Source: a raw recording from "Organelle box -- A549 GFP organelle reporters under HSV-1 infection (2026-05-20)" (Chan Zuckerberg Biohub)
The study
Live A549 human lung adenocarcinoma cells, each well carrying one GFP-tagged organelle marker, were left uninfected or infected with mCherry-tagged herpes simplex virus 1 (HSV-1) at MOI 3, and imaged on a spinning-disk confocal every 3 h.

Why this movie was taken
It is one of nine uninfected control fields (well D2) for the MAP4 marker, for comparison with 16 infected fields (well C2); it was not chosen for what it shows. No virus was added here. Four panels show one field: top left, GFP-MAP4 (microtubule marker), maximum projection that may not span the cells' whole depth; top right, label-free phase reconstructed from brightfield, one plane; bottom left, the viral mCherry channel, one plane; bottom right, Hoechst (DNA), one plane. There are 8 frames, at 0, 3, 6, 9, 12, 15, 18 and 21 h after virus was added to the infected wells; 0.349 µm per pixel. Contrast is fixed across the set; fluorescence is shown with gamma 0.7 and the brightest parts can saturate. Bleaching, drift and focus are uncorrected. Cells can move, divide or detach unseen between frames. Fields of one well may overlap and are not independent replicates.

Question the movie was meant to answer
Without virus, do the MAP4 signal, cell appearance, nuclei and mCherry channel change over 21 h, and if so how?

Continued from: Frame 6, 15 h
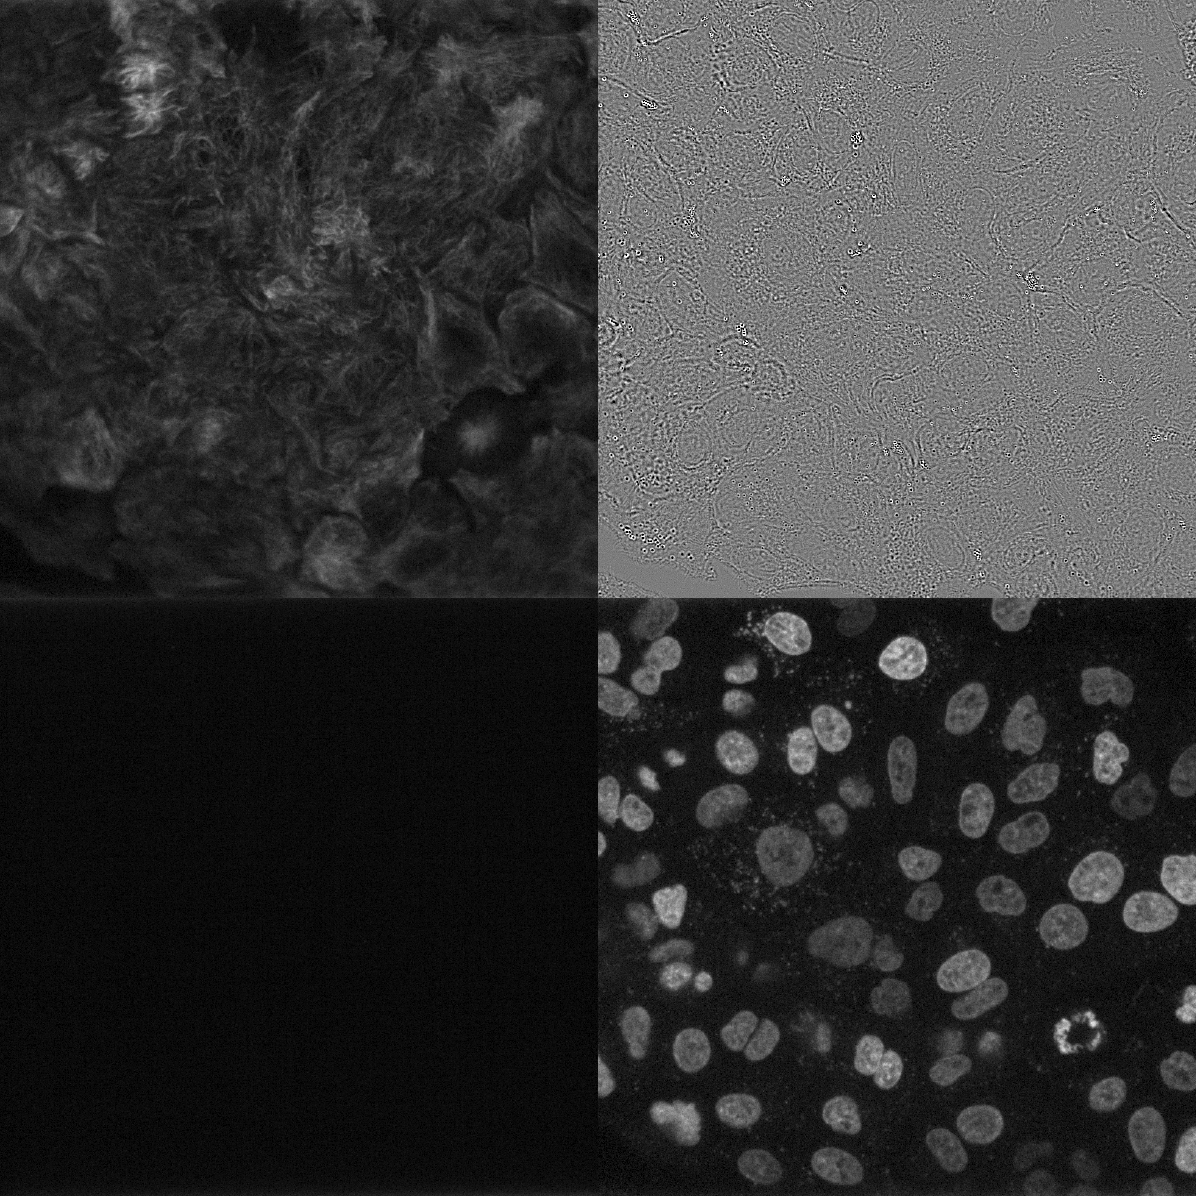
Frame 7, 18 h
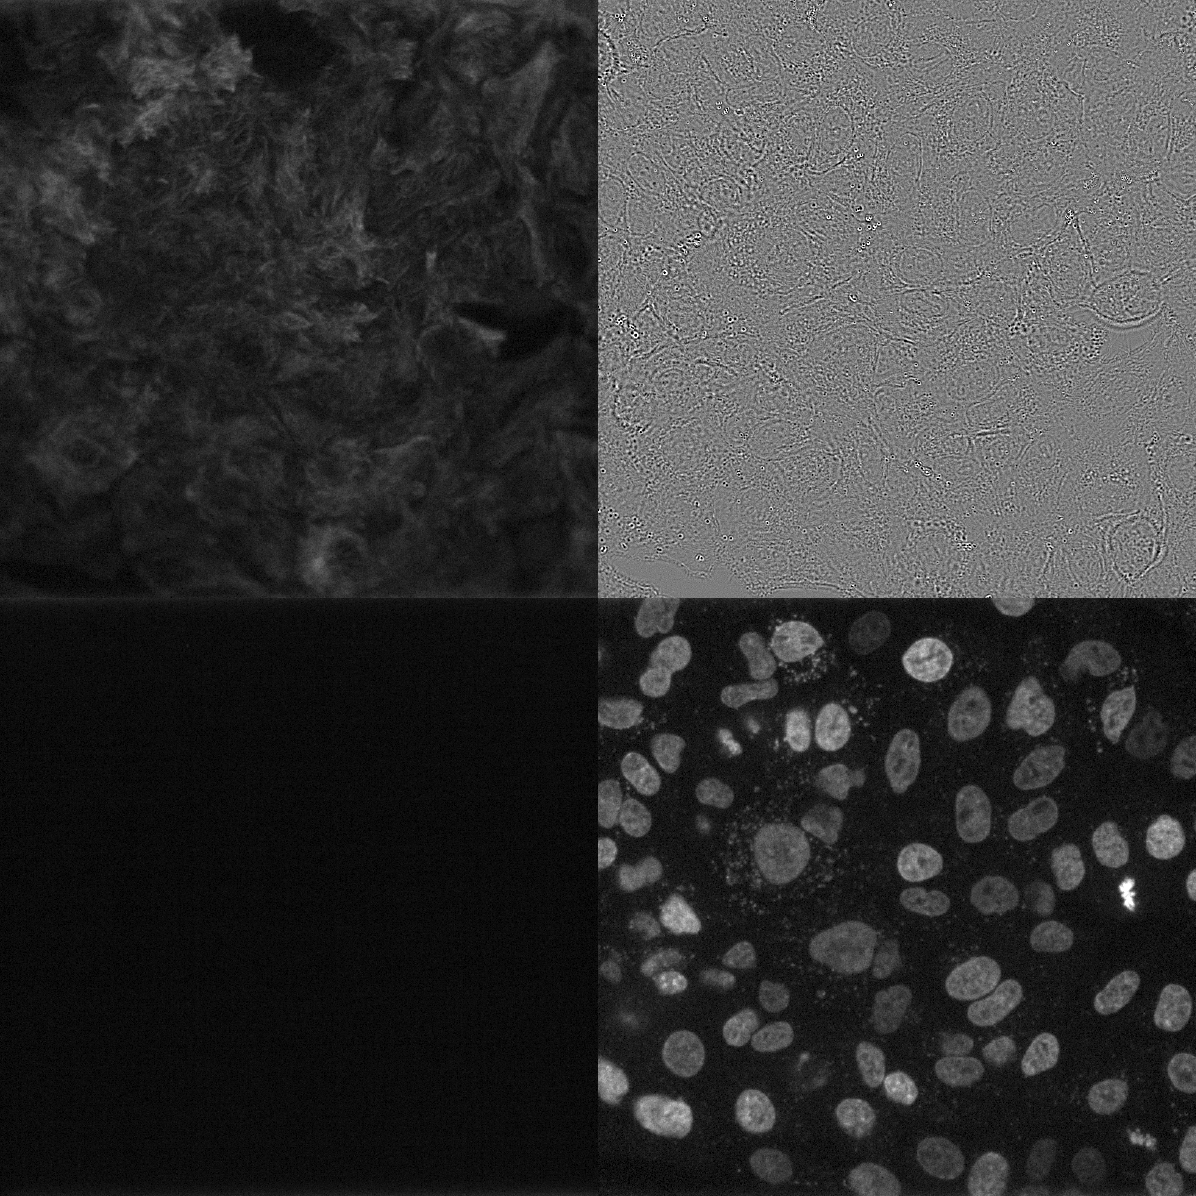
The uninfected sheet is still dividing, and the cell that showed its spindle at 15 h has probably finished mitosis. Two smooth oval nuclei now flank the site of its chromosome ring, and interphase MAP4 texture has returned there, as expected once the spindle disassembles and daughters respread.

The two compact masses at the upper left have become larger, smooth nuclei, supporting the anaphase or telophase reading. The two small nuclei above and to their right have enlarged and elongated, consistent with daughters in G1.

New mitoses replace these. At the upper left, a large round nucleus has given way to one bright compact mass and a fainter one out of focus, probably anaphase or telophase, and the nucleus just below it to two smaller ones of unequal focus, probably daughters. Near the right edge, a cell has rounded up and holds a dense, metaphase-like plate seen edge-on. Its retraction briefly bares substrate between neighbours, and its site is dark in MAP4, so its spindle probably lies above the projected depth. A second rounded cell near the lower right corner contains irregular condensed chromatin.

MAP4 filaments look somewhat dimmer and softer, which focus or bleaching could explain, so I see no clear array remodelling. mCherry stays dark.

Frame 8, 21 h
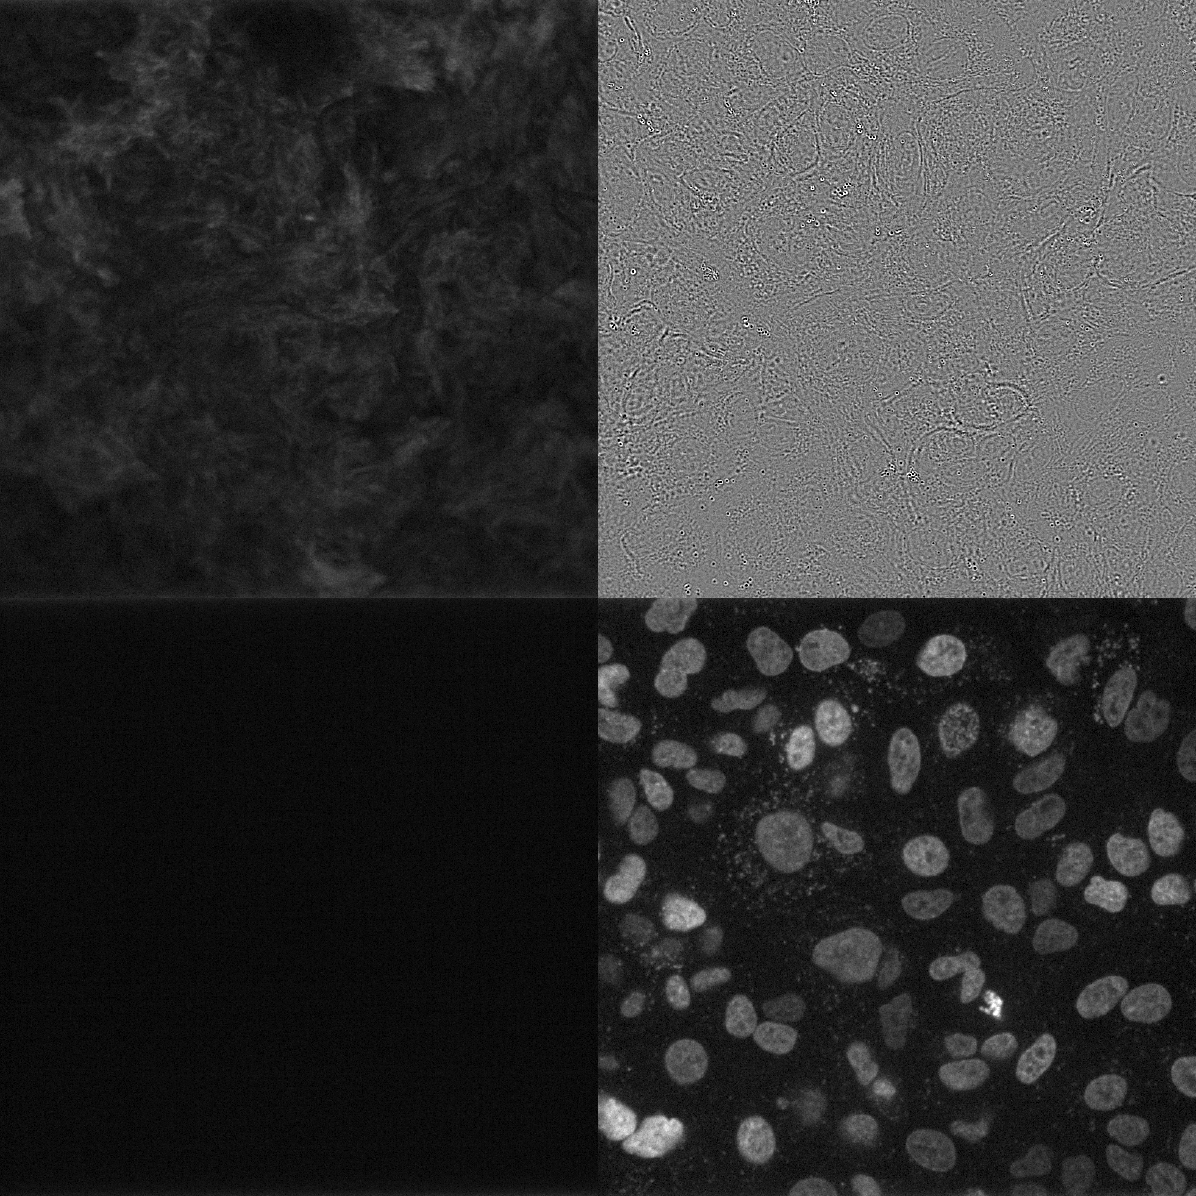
The uninfected sheet is still dividing at 21 h and now covers the field. The metaphase cell near the right edge has flattened and two bright, crumpled nuclei lie around its plate's position, probably new daughters. MAP4 texture has returned to its dark site, as expected when an interphase array regrows. The second rounded cell has also flattened, with two small nuclei nearby, supporting mitosis there.

Below mid-sheet, two large abutting nuclei have given way to a compact chromosome mass, probably prometaphase or metaphase, beside two narrow, bent nuclei. One neighbour may have divided while the other entered mitosis. Above them, an oval nucleus has become finely speckled, probably chromatin condensing in prophase.

Cells have spread across the last lower-left opening. MAP4 is dimmer and softer, continuing the 18 h decline; focus, bleaching or crowding could explain it, so MAP4 intensity drifts without virus. mCherry remains dark, and mitotic rounding reverses throughout, with no widespread death.

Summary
These A549 cells form an adherent sheet that grows by division and spreading. At 0 h the sheet had open gaps and one anaphase or telophase cell. To divide, a cell rounds up, dismantles its interphase microtubule array and builds a spindle, then its daughters flatten and regrow an array. Rounded cells with condensed chromatin at 6 h were replaced by flat cells and probable daughters at 9 h. At 15 h one cell showed a chromosome ring around a MAP4 focus. By 18 h two oval nuclei flanked that site and interphase texture had returned. Clumped chromatin at 12 h also gave way to two small nuclei, so it was probably a division rather than a death. Further mitoses appeared at 15, 18 and 21 h.

Neighbours closed the main channel by 9 h, its last wedge by 15 h and the lower-left opening by 21 h; rounding cells re-exposed substrate only briefly. Countable nuclei rose about 1.5-fold from 6 to 21 h, with similar rises in two other uninfected fields of this well. Proliferation is the probable main cause, although movement into the field also affects the count. GFP-MAP4 went from faint at 0 h to a resolved network by 6 h, rearranged with cell shape, and was dimmer and softer at 18 and 21 h. One flat cell at the upper edge stayed dark in MAP4, so reporter level probably differs between cells.

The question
Partly answered. Without virus, mCherry stays dark in all eight frames, clear at this display contrast. Cells change by spreading and by reversible mitotic rounding (0 to 6, 9, 18 and 21 h), with no widespread death. Nuclei become denser, and condensed chromatin recurs as cells divide, so rounding or condensation alone would not indicate infection. MAP4 changes visibly (0 to 6 h, then 15 to 21 h). Focus probably explains much of the early rise: nuclei and phase sharpen with it, and two other uninfected fields of this well show filaments at 0 h, blur at 3 h and recover by 6 h. Their MAP4 peaks at 9 or 12 h rather than at 15 h as here, so no common time course is evident. Bleaching, crowding and reporter level cannot be separated, and the intensity trend remains unresolved. No lasting collapse of the array appears. Effects of infection require the infected fields, seen at the same 3 h spacing.

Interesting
1. A very large mid-sheet nucleus (about 2.5 times the median area) persists without visible division from 0 to 21 h, surrounded by Hoechst puncta clear by 3 h. The cell could be polyploid or senescent, and the puncta lysosomal dye, mitochondrial DNA or mycoplasma. Persistence is fairly certain, the causes are not. Test with DNA content, EdU and senescence staining, lysosomal and mitochondrial markers, and mycoplasma PCR.

2. A bilobed or paired nucleus at the upper left keeps its form from 0 to 21 h, suggesting a stable shape or binucleate cell rather than death, whereas a budded nucleus nearby was replaced by two compact masses at 15 h and probably divided. Confidence is moderate; lobed and overlapping nuclei look alike here. Test with z-stacks, lamin staining and a membrane marker.

3. The 15 h chromosome ring around one MAP4 focus could be an end-on prometaphase or a transient monopolar spindle. Two nuclei at 18 and 21 h favour successful bipolar division, with moderate confidence. Test by imaging centrosomes and H2B every few minutes through the full cell depth.

